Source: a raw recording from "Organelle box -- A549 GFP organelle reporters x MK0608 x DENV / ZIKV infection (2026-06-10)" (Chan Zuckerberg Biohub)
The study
Live A549 human lung adenocarcinoma cells, each well with one GFP organelle marker and one mCherry virus reporter, are filmed with or without dengue or Zika virus, in MK-0608 (an inhibitor of viral genome replication) or its solvent DMSO.

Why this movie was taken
It is one field of many in a comparison of drug and infection, not chosen for what it shows. This is well 04: uninfected, 30 µM MK-0608, so a drug control without virus. Top left: GFP-TOMM20 (mitochondrial outer membrane), maximum projection that may not span the whole cell depth. Top right: label-free phase, one plane. Bottom left: mCherry pAL17, a Zika translocation sensor; from general knowledge, such sensors are anchored in the endoplasmic reticulum and move into the nucleus when cut by the viral protease. Bottom right: merge, GFP green, mCherry magenta. Four frames at 0, 6, 12 and 18 h after the first; drug timing is not stated. 0.352 µm per pixel; spinning-disk confocal; fixed contrast, gamma 0.7, brightest parts can saturate. Bleaching, drift and focus are uncorrected; cells can move, divide or detach unseen between frames.

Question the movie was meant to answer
In uninfected cells given MK-0608, do the mitochondrial network, the sensor's location and the cells themselves change over 18 h, and if so how?

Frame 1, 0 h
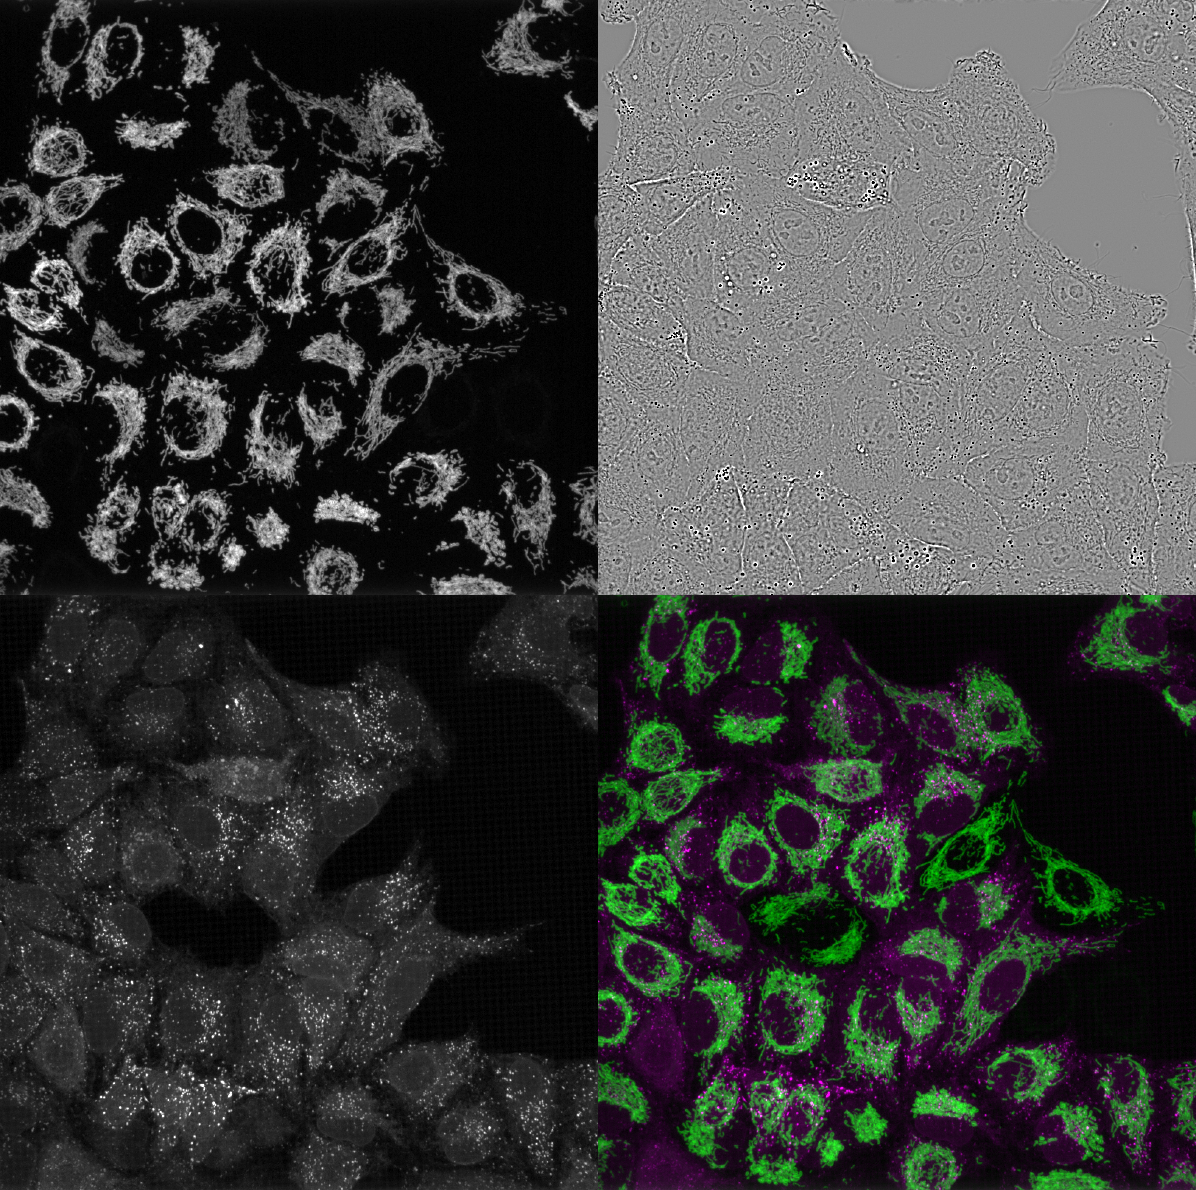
These A549 cells form an epithelial-like sheet with a free border, where cells extend processes and ruffled edges into open space. Their mitochondria normally fuse, divide and travel along microtubules, and TOMM20, an import receptor of the outer membrane, outlines them. MK-0608 is an adenosine analogue (7-deaza-2'-C-methyladenosine) whose triphosphate stops viral RNA polymerases. Without virus, the question is what it does to the host: the mitochondrial RNA polymerase can also insert the related 2'-C-methyl-ATP and then stall, although it uses it very poorly (PMC3499576), so mitochondrial harm is a reasonable concern. The sensor should stay out of the nucleus unless a viral protease cuts it.

At this point most cells look healthy and keep long, thread-like mitochondria packed around the nucleus, as a ring in some and a one-sided crescent in others. The exceptions lie toward the crowded lower side: several cells hold shorter, denser mitochondria, and one at the lower right already has a cluster of rounded beads. Phase shows intact nuclei with nucleoli, and one cell packed with refractile granules or vacuoles.

The sensor gives a dim haze plus bright cytoplasmic puncta, possibly endolysosomes holding acid-resistant mCherry. The haze also covers nuclei, in some cells as strongly as the cytoplasm or more, so nuclear signal exists without protease. Expression is mosaic: some cells with mitochondrial GFP lack the sensor, a few sensor-positive cells have almost no GFP-TOMM20, and two flat cells at the right border have almost neither.

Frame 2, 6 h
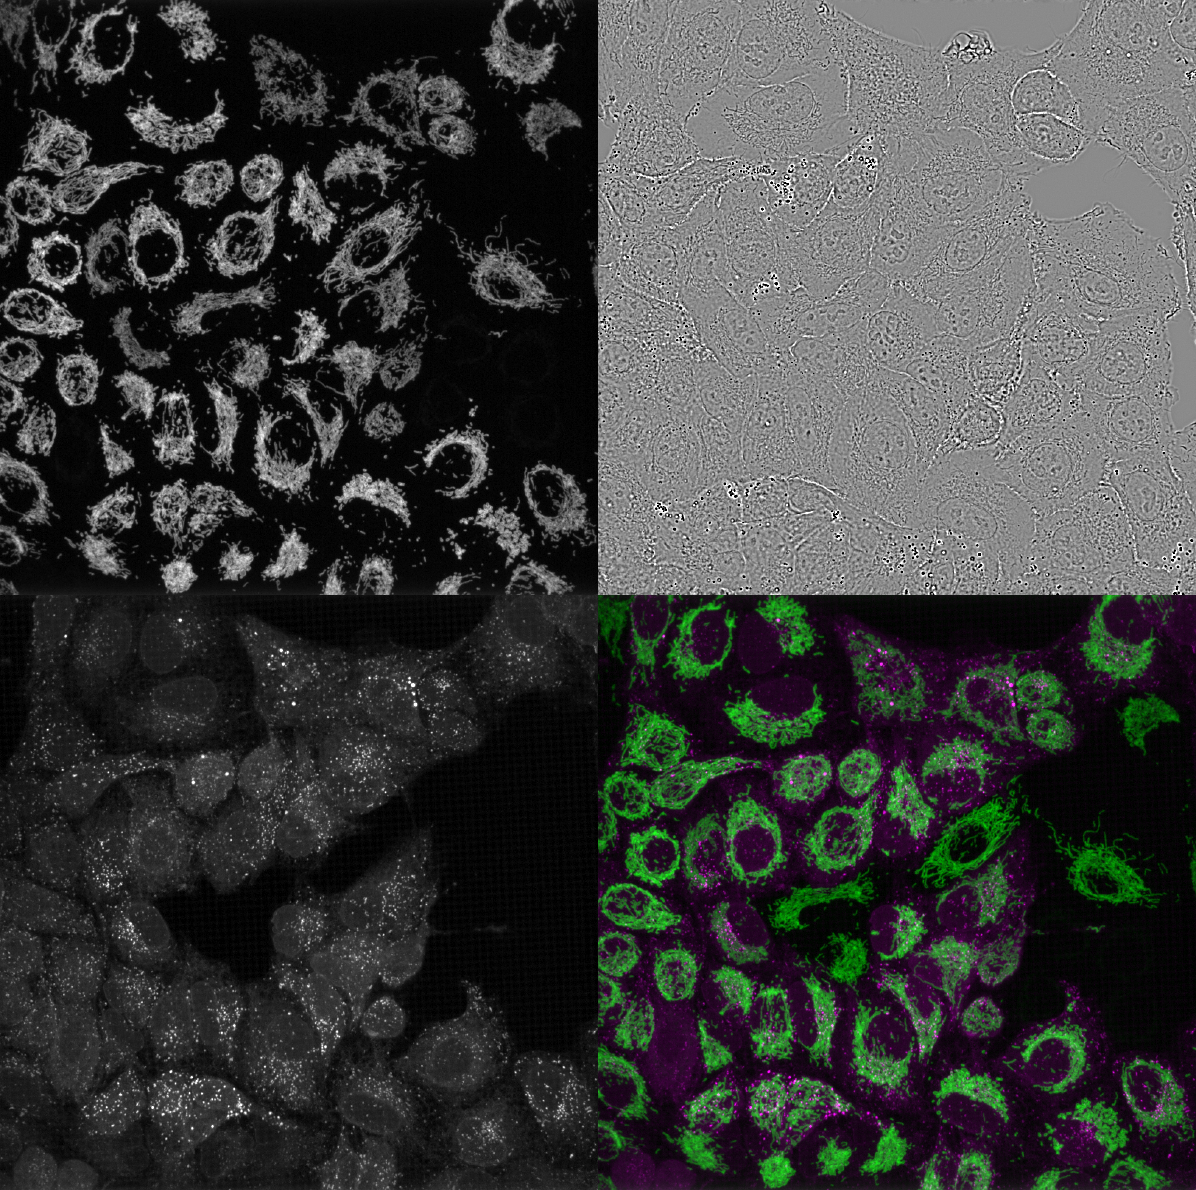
The A549 cells keep dividing and spreading, so 30 µM MK-0608 is not causing obvious acute harm. The clearest case is at the right border: where two cells almost without TOMM20 or sensor lay, four such cells now sit together, so both have probably divided. Beside them, an elongated cell that had reached toward open space has apparently become two small, rounded cells with the same moderate TOMM20. At the upper border, two small, rounded neighbours pressed against each other, each with a compact ball of mitochondria, now sit where one larger cell was; they are probably daughters that have not yet flattened. The granule-packed cell also seems to have become two smaller cells that share its granules, so it was probably viable. Mitosis itself was missed, and mothers already past S phase could divide without new DNA synthesis, so this says little about entry into the cycle.

The sheet has spread, and cell-free space has fallen from about 10% to 3% of the field. Most mitochondria remain thread-like, with long strands reaching outward in a border cell. The lower-right cell that was beaded at 0 h still is, and its neighbour's crescent is now clearly made of short, rounded mitochondria. Most other cells lack this, so a state of these few cells fits better than a general drug effect. Respiratory proteins turn over slowly, so mitochondrial RNA polymerase inhibition could still be hidden. The sensor remains a haze with cytoplasmic puncta, without a general nuclear shift.

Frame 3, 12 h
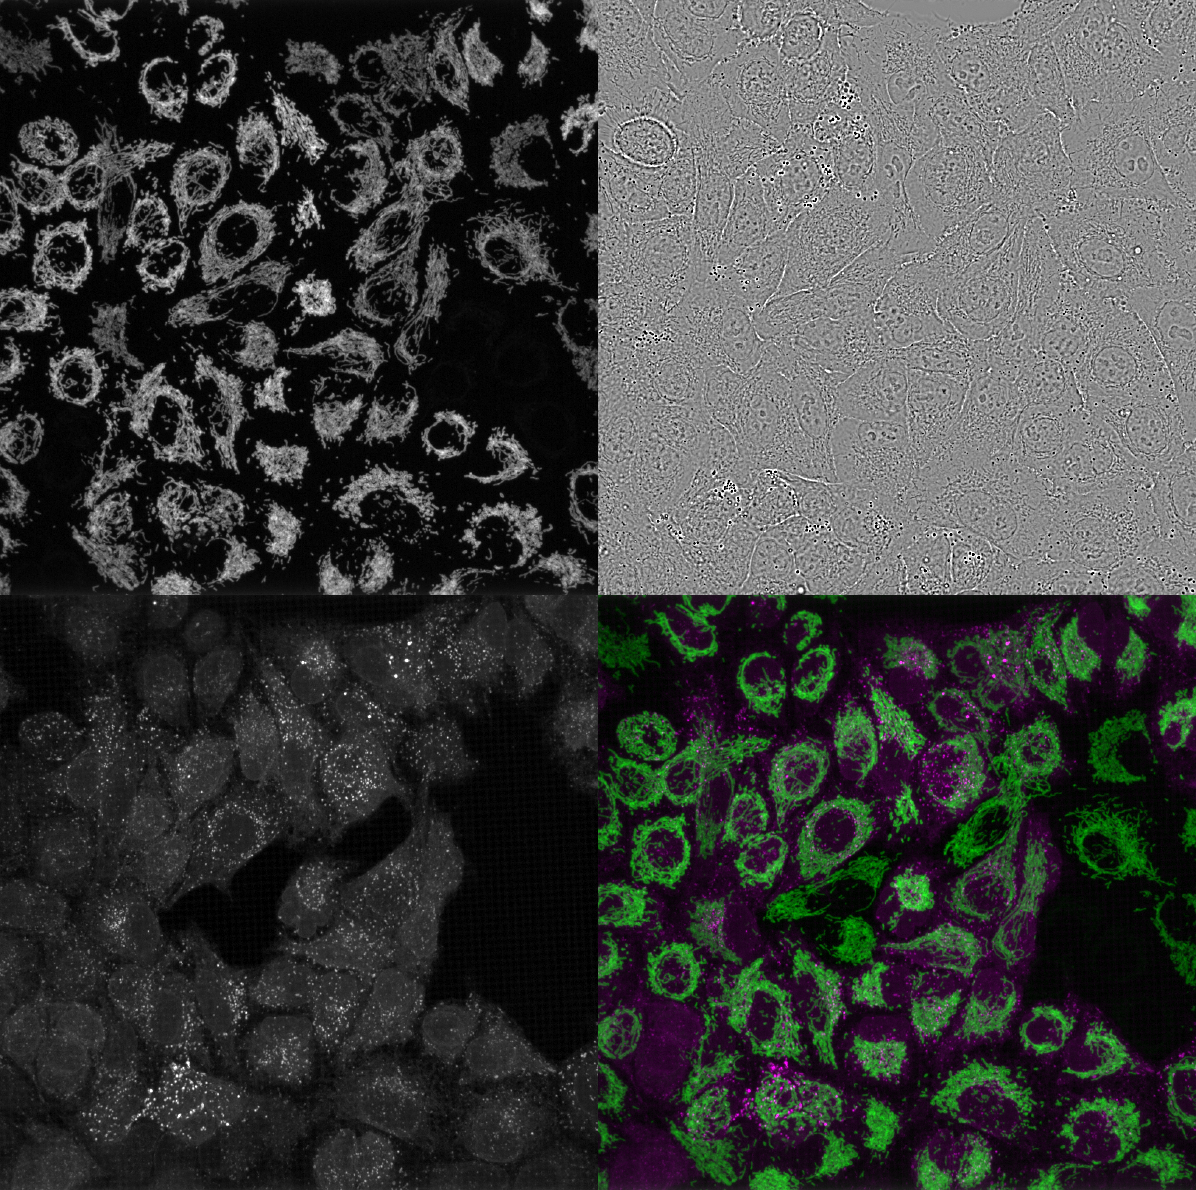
The A549 cells have closed nearly all of the open space, leaving well under 1% of the field bare, and are now packing into a confluent sheet, so under 30 µM MK-0608 they still spread, move and probably proliferate. The rounded pair at the upper border is gone as such, most likely flattened into the sheet. Where one large cell lay toward the upper left, two smaller neighbours with matching mitochondrial rings now sit side by side, probably sisters from an unseen division. At the left edge one cell has rounded up and stands proud of its neighbours with its mitochondria gathered inside, perhaps close to a division.

The mitochondria follow cell shape. Elongated cells wedged together at the right side of the sensor-positive group hold long, parallel strands, probably aligned along microtubules, while some small, crowded cells hold dense clumps. The beaded cell at the lower right survives: its mitochondria now curve around the nucleus but are still short and rounded, so their position has changed without clear recovery of the network. Its neighbour has enlarged, and its short mitochondria are scattered more widely. Thread-like networks elsewhere argue against general fragmentation; respiration is untested.

The sensor keeps its haze and puncta, with no general nuclear shift, as expected without protease.

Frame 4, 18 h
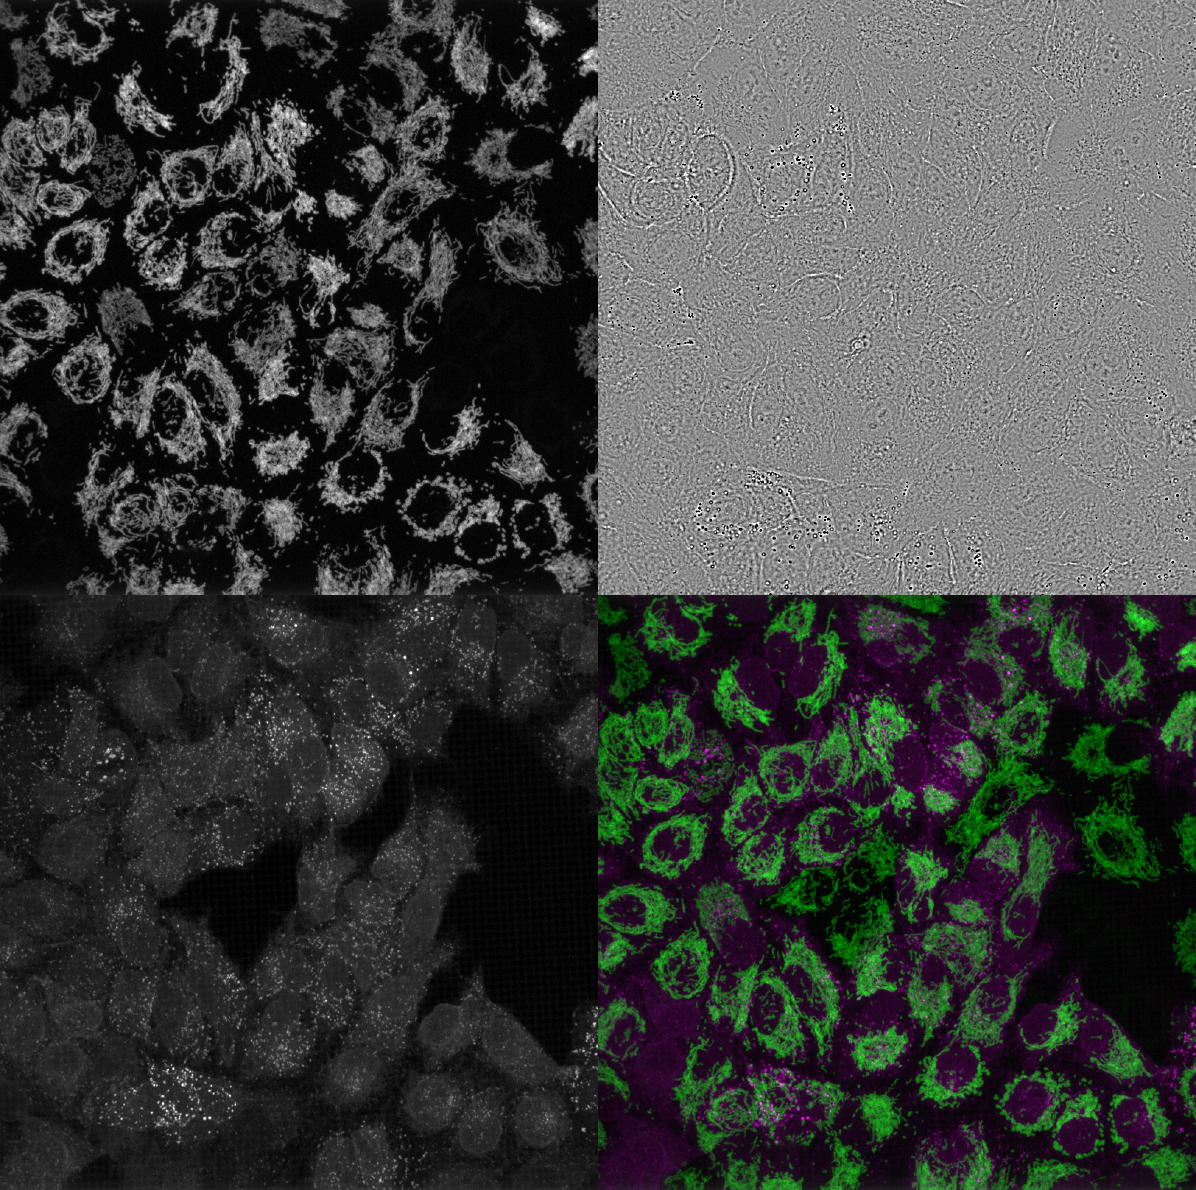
The A549 cells have filled the remaining gap and keep increasing in number under MK-0608, and one now appears to be caught in mitosis. At the left, a spread, dim-TOMM20 cell with long strands seems to have become a round one with short mitochondria scattered throughout. Across its middle the sensor haze is interrupted by a dark bar about 10 by 3 µm, with puncta on both sides, which fits a metaphase plate seen edge-on excluding the reporter. Short mitochondria fit too, since DRP1 cuts them in mitosis. DNA is not labelled, so the stage is an inference. The island lacking the sensor also grows: where a long cell and a small neighbour sat, three cells with similarly dim TOMM20 now lie, so the long cell probably divided.

At the lower right, about four small cells now carry rounded, beaded mitochondria where two larger affected cells lay. Division passing on the state is likely, though spread to neighbours is possible. DMSO wells of the same experiment also contain cells with short, beaded mitochondria, so the state does not need the drug. A modest drug contribution remains possible. Most cells still keep threads.

The sensor remains haze and puncta, with the brightest signal about a third weaker than at 0 h, which bleaching or focus could explain. The beaded cells' nuclei stand out in the haze, but so do those of some thread-bearing neighbours, and all stay far below the bright nuclei of Zika-infected DMSO cells. This probably reflects background distribution rather than cleavage.

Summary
A549 cells kept under MK-0608 without virus behaved as a growing epithelial sheet. Mitochondria, outlined by GFP-TOMM20, normally balance fusion, fission and transport along microtubules, so their layout follows cell shape. At 0 h most cells held thread-like networks around or beside the nucleus, and about a tenth of the field was open. By 6 h open space was near 3%, two cells almost without TOMM20 had become four, and small rounded pairs looked like recent daughters. By 12 h the sheet was almost closed, and elongated cells carried parallel strands. By 18 h it was confluent and more crowded, and one round cell showed a bar-shaped gap in the sensor that fits a metaphase plate. A local group at the lower right departed from the thread-like pattern from the start: one cell was already beaded at 0 h, it and a neighbour had short, rounded mitochondria at 6 and 12 h, and about four small cells did at 18 h. The sensor stayed as a haze with cytoplasmic puncta, in patches of expressing cells beside patches without it.

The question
Partly answered. The cells changed most: they spread, filled the gap and very probably divided (compare 0, 6 and 12 h with 18 h), with no clear cell death. Most mitochondrial networks stayed thread-like and followed cell shape. Beading was present at 0 h and later involved more cells of one group. The sensor showed no general move into nuclei in any frame, as expected without protease, although nuclear haze was there from 0 h; in Zika-infected DMSO cells of the same experiment, many nuclei become uniformly bright by 18 h. The movie itself has no DMSO comparison, pre-drug frame or known drug timing. Two uninfected DMSO fields, which were already nearly closed at 0 h, also hold cells with short, beaded mitochondria, so nothing here needs MK-0608 as its cause, but a few fields at different density cannot exclude a small effect. The movie shows mitochondrial shape, not respiration, and six-hour gaps hide most mitoses and blur cell identities.

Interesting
1. Beaded mitochondria cluster among lower-right neighbours. They could be an inherited state, shared local stress, or slow drug harm in susceptible cells; their presence at 0 h and in DMSO wells weakens the last. The shape is clear, but descent is a guess. Tracking every few minutes, membrane-potential dye, mitochondrial transcript measurement and density-matched DMSO wells would separate these.

2. Sensor haze covers nuclei without virus, sometimes standing out from the cytoplasm, in beaded and thread-bearing cells alike. It could be soluble mCherry fragments, incomplete ER anchoring or signal from above and below the nucleus; nuclear mCherry has been reported in uninfected HeLa cells (PMC13399571). The haze is clear, its source is not. Optical sections, an uncleavable sensor and a blot for fragments would tell, and would set the baseline for infected wells.

3. A lower-left group, about 6% of the field, keeps a third to a half of the brightest puncta from 0 to 18 h, where phase shows dense refractile granules. These cells may store undegraded mCherry in enlarged lysosomes; some red proteins do accumulate in lysosomes after cleavage, as shown in worms (PMC10085801). The regional overlap is fairly certain, but individual puncta do not clearly coincide with individual granules. LysoTracker or LAMP1, lipid dye and bafilomycin could test this.

